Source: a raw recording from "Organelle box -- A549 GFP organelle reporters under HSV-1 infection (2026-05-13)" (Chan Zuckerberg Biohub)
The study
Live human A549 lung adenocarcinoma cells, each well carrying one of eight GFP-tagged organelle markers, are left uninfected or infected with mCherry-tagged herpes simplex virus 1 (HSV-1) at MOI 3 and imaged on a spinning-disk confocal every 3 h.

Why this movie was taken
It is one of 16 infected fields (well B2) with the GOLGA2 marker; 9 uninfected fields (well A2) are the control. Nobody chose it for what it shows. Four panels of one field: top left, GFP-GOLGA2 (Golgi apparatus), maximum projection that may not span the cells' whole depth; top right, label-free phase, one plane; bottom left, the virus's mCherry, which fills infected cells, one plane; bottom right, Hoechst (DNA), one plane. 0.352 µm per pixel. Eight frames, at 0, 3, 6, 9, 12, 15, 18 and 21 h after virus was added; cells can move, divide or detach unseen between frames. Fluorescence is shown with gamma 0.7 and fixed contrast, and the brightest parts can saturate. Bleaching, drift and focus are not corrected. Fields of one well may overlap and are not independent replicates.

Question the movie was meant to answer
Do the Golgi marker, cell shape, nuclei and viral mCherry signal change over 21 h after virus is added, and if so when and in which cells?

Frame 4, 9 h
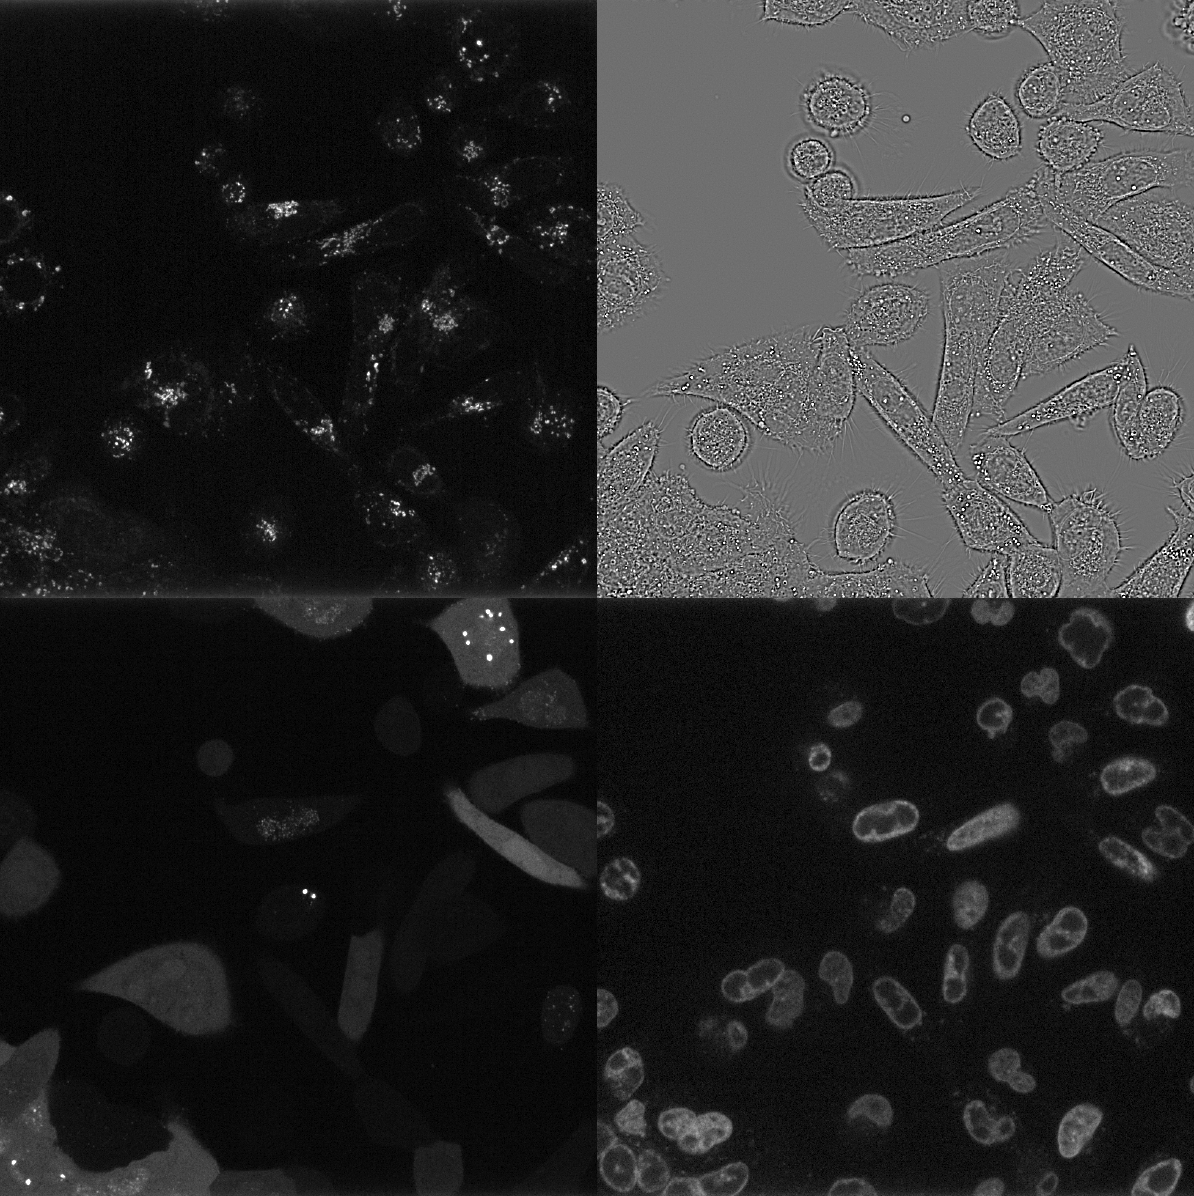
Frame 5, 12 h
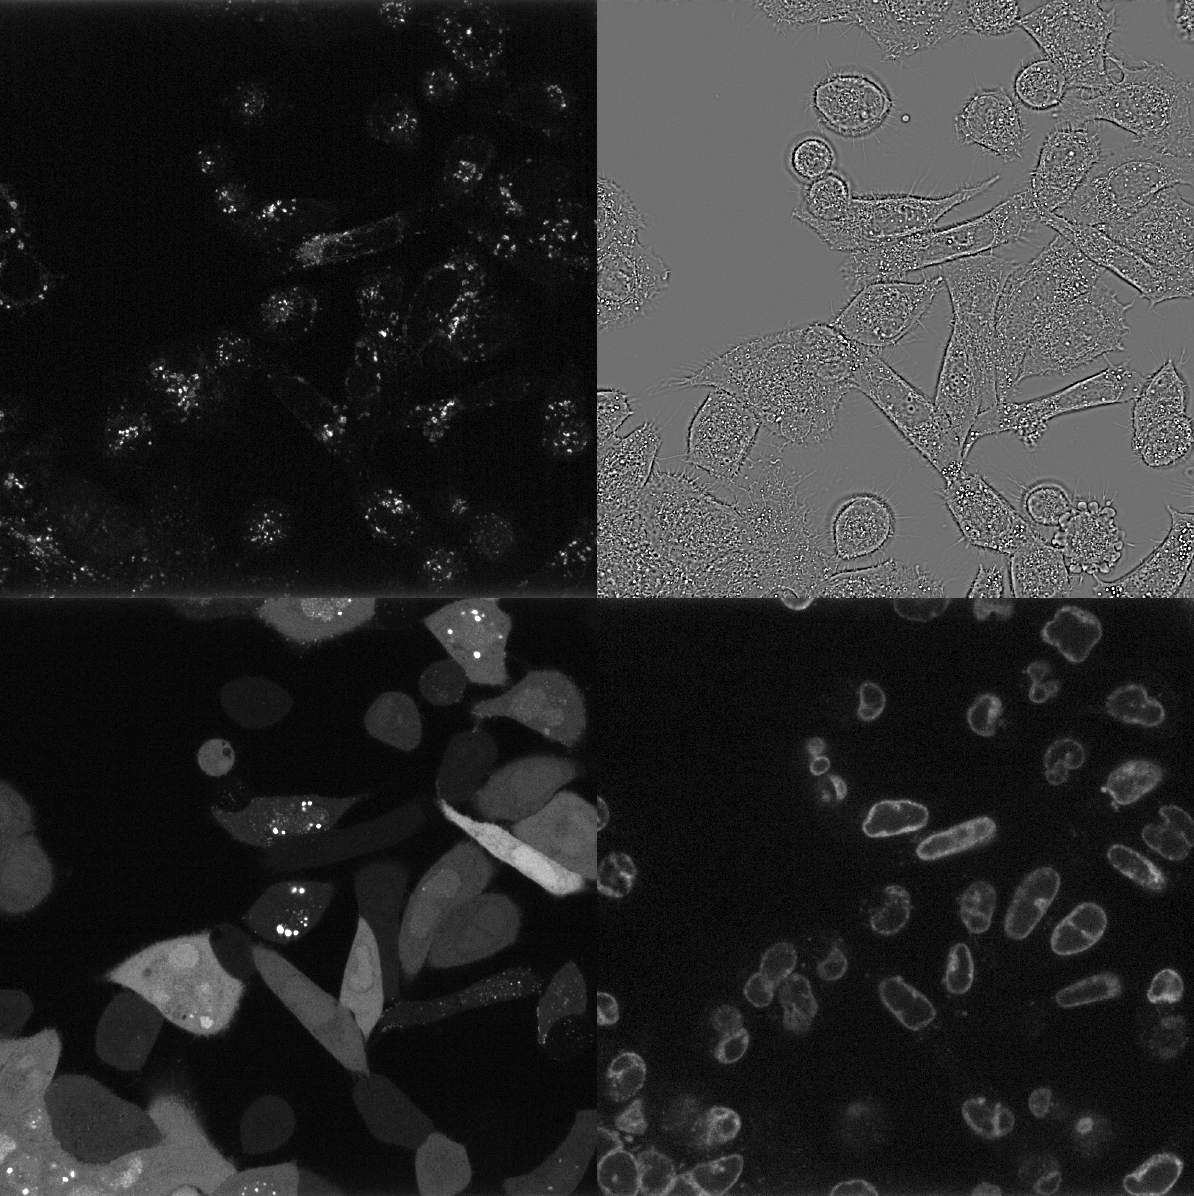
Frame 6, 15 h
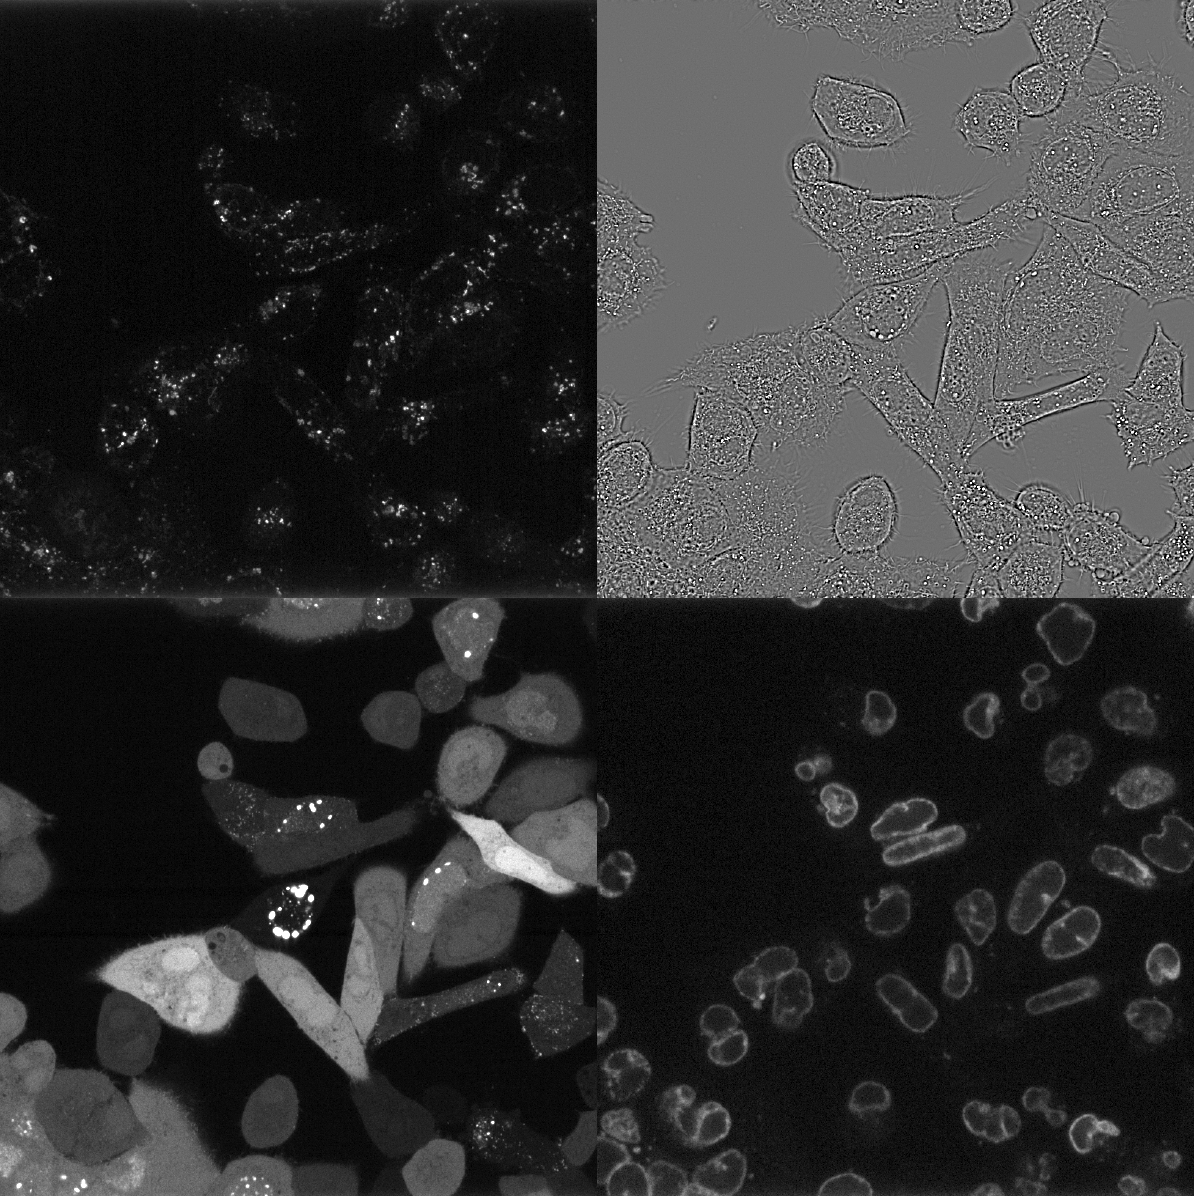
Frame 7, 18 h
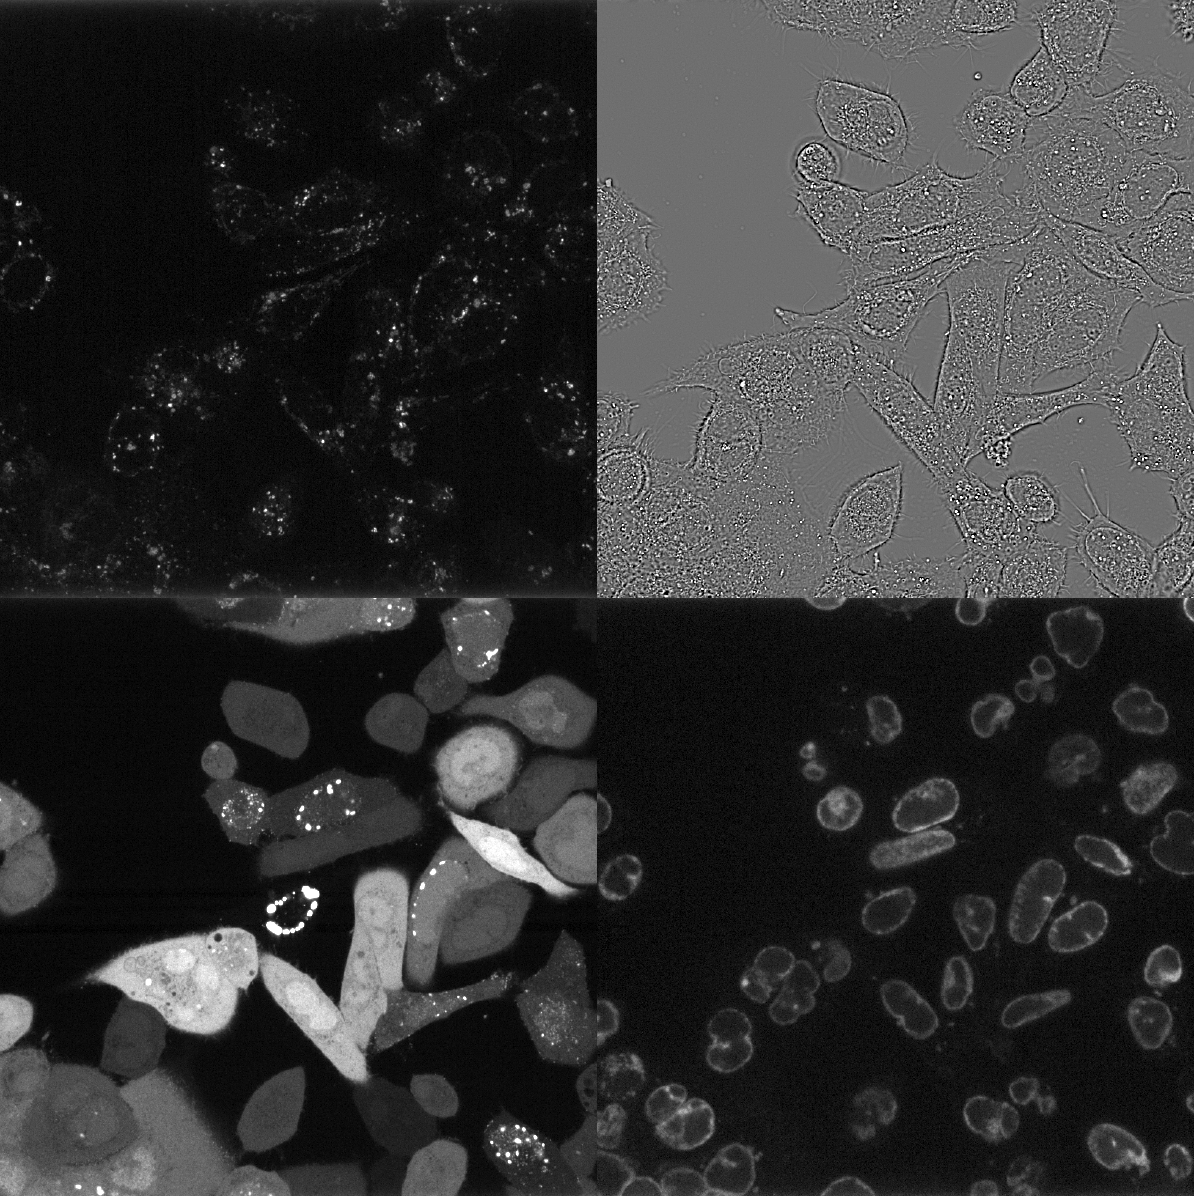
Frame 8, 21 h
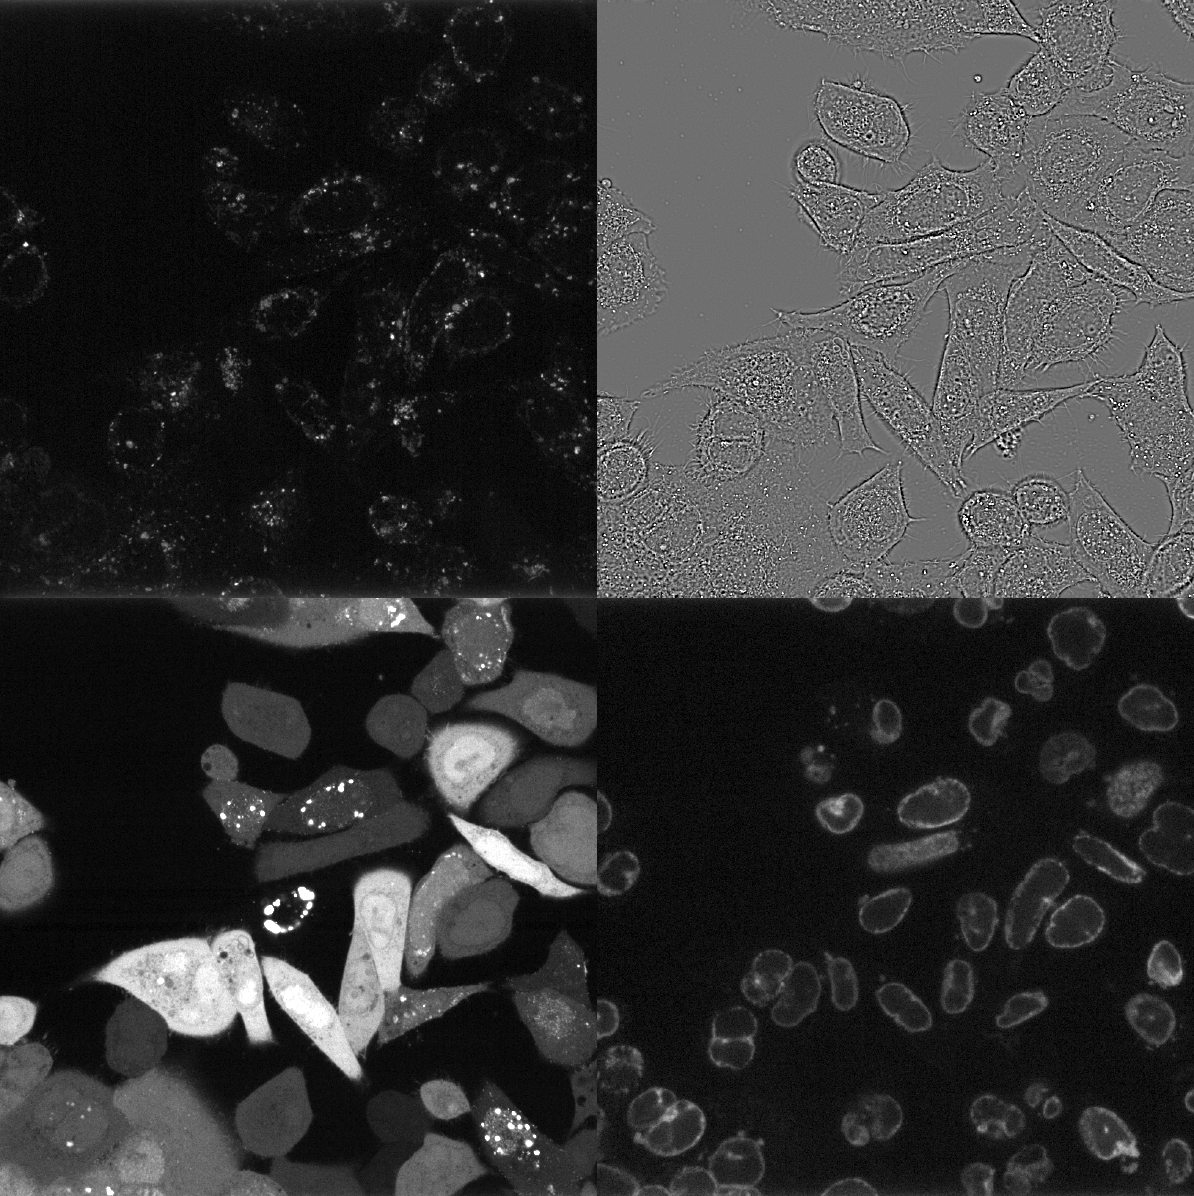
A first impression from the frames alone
Reporter foci form in some of the dimmest cells while most of the strongest expressers stay diffuse. Seen: at 9 h the future bead-ring cell already has two bright foci with almost no diffuse mCherry, and the elongated cell has puncta on a very dim background at 12 h. Several far brighter neighbours stay diffuse to 21 h; the multinucleate cell has only a few small spots. Inference: if one protein condensed above a fixed concentration, the brightest cells should form foci first, so a simple threshold fits poorly. Cells may differ in a binding partner or viral stage, or the stock may hold variants expressing the reporter in different forms, such as free versus fused. A mixed stock is a guess, but it would explain stable differences between neighbours.

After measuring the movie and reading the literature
Viral reporter clumps poorly predicted by cell brightness
In one well of herpes-infected lung cells the virus's red label formed large bright spots in 13 of 83 scored nuclei at 9 h and 30 of 114 at 12 h; a few very dim cells did so and many bright ones did not, but dim cells were not favoured overall, and the spots resemble known clumps of tagged viral shell protein.

Herpes simplex virus builds capsids in the nucleus while pushing host chromatin to the nuclear edge. Here it carries an unspecified mCherry label. The first reader saw very dim cells with bright foci beside bright smooth cells, and suspected a mixed stock.

What does not hold comes first. Dim cells are not favoured: no infected field of four shows a significant bias to dim cells at any time. With large foci, recovered at 99-100% below 450, nuclei with foci number 13/83 at 9 h, 30/114 at 12 h and 25/88 at 21 h. Pooled, they are mildly commoner in brighter nuclei at 9 and 12 h (rho 0.30, 0.44), fading later. By field this is significant in none of four at 9 h and three of four at 12 h. The main field was not among them and leans the reader's way at 15 h (-0.31, p=0.11). Foci nuclei are also larger, which may contribute.

What holds: the named cells are as described, the mixture appears in all three other infected fields of the same well, and the one uninfected field has 0/160 nuclei with foci. Diffuse level predicts foci poorly: 12-16 of each 21-29 brightest-quartile nuclei lack a large focus. One whole-cell threshold is therefore unlikely.

Could imaging make this? In part. mCherry is one plane, so hidden foci cannot be excluded; bright cells clip and mask small foci. The mCherry panel is not a projection or average. Two early detectors were biased in opposite directions and were dropped.

The cause is untested. In the clearest cells large foci lie at the nuclear rim or in chromatin-poor nuclei after a grainy stage, although foci overall showed no rim enrichment. In two hand-picked, apparently binucleate cells the more marginated nucleus had more large foci at 9 h (9 v 1, 2 v 0) with equally bright cytoplasm. But margination did not predict which of 71 nuclei gained foci by 12 h (11 did; p=0.21), so nuclear stage is only a hint. In one bead-ring cell diffuse signal faded as foci grew; 14 foci tracks did not show this in general.

Nagel and colleagues (opened) describe grainy nuclei and then aggregates in a fraction of cells with tagged VP26; a review calls these assemblons. If this reporter is such a fusion, an inference, the finding is a live A549 example of known aggregation. What remains new is only the count against brightness. A mixed stock is neither needed nor excluded. Tag identity, z-stacks and single-plaque virus would decide.

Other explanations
1. Mixed stock (free and fused mCherry, or loss of the fusion), about 25%. For: stable differences between neighbours; diffuse and focal signal together; would tolerate weak dependence on brightness and the plateau near 30%. Against: nothing decisive; the 2 binucleate cells converge over time. Untested.

2. One whole-cell concentration threshold, about 5%. For: pooled rho +0.30 and +0.44 at 9-12 h. Against: foci at diffuse 11-313; 12-16 of 21-29 brightest-quartile nuclei without large foci. A threshold on an unseen fraction remains open.

3. Imaging: clipping, haze, one plane. Real and partial. Small foci in bright cells are largely undetectable (recovery 0.04 in the top quartile at 12 h). Large in-plane foci are detectable below 450. Foci out of the single plane could make some nuclei look smooth and cannot be tested.

4. Haze from foci, or larger nuclei, producing the positive relation: foci nuclei had larger segmented area (2128 v 1559 px at 12 h, p=0.0003), so more area or merged nuclei may contribute; not separated.

5. Lysosomal, autophagic or Golgi mCherry: about 10% for the cytoplasmic puncta; unlikely for rim foci, which in the bead-ring cell are largely separate from GOLGA2.

6. Bead-ring fading by leakage, flattening or focus change and not sequestration: open, 1 cell.

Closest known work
Nearest: PMC3432071 (Nagel 2012; opened, passages read), HSV-1 with tagged VP26. Same: grainy nuclei, then nuclear aggregates in a fraction of cells; depends on tag, cell type and infection stage. Different: mostly Vero, fixed, known tag. Left as new: only live per-nucleus counts against diffuse level in A549, with an unidentified tag.

PMC4664988 (2015 review; opened, passages read): capsid-protein 'assemblons', also in wild-type infection, linked to expression level and tag dimerisation.

PMC8673650 (2021; opened, passages read): VP26-mCherry with live Hoechst in Vero; capsids in chromatin-poor regions. Different: single capsids, no neighbour comparison.

PMC2913958 (abstract only): mutated-VP26 virus with nuclear aggregates.

PMC6570482, PMC10374626 (abstracts only): single-cell HSV-1 variability; no reporter foci in the abstracts.

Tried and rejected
- Fixed low-amplitude detector: rho +0.73 to +0.78 at 12-21 h by counting noise in bright cells.
- Noise-scaled detector: blind in bright cells, so its rho (+0.23 at 9 h to -0.11 at 21 h; main field -0.16 and -0.26 at 12 and 15 h) is biased towards the first reader's claim; replaced by the large-focus test.
- Nuclei >=450 excluded: dark extremes of equal size also occur (5/16 at 18 h, 11/24 at 21 h).
- Rim enrichment: not shown.
- Margination as predictor of foci, cross-sectional and 9-to-12 h: not supported.
- Diffuse depletion as a general feature: not found; 21 h/12 h ratio 2.18 in 14 foci tracks v 1.89 in 31 others, p=0.83.
- Field overlap by Hoechst correlation: uninformative.

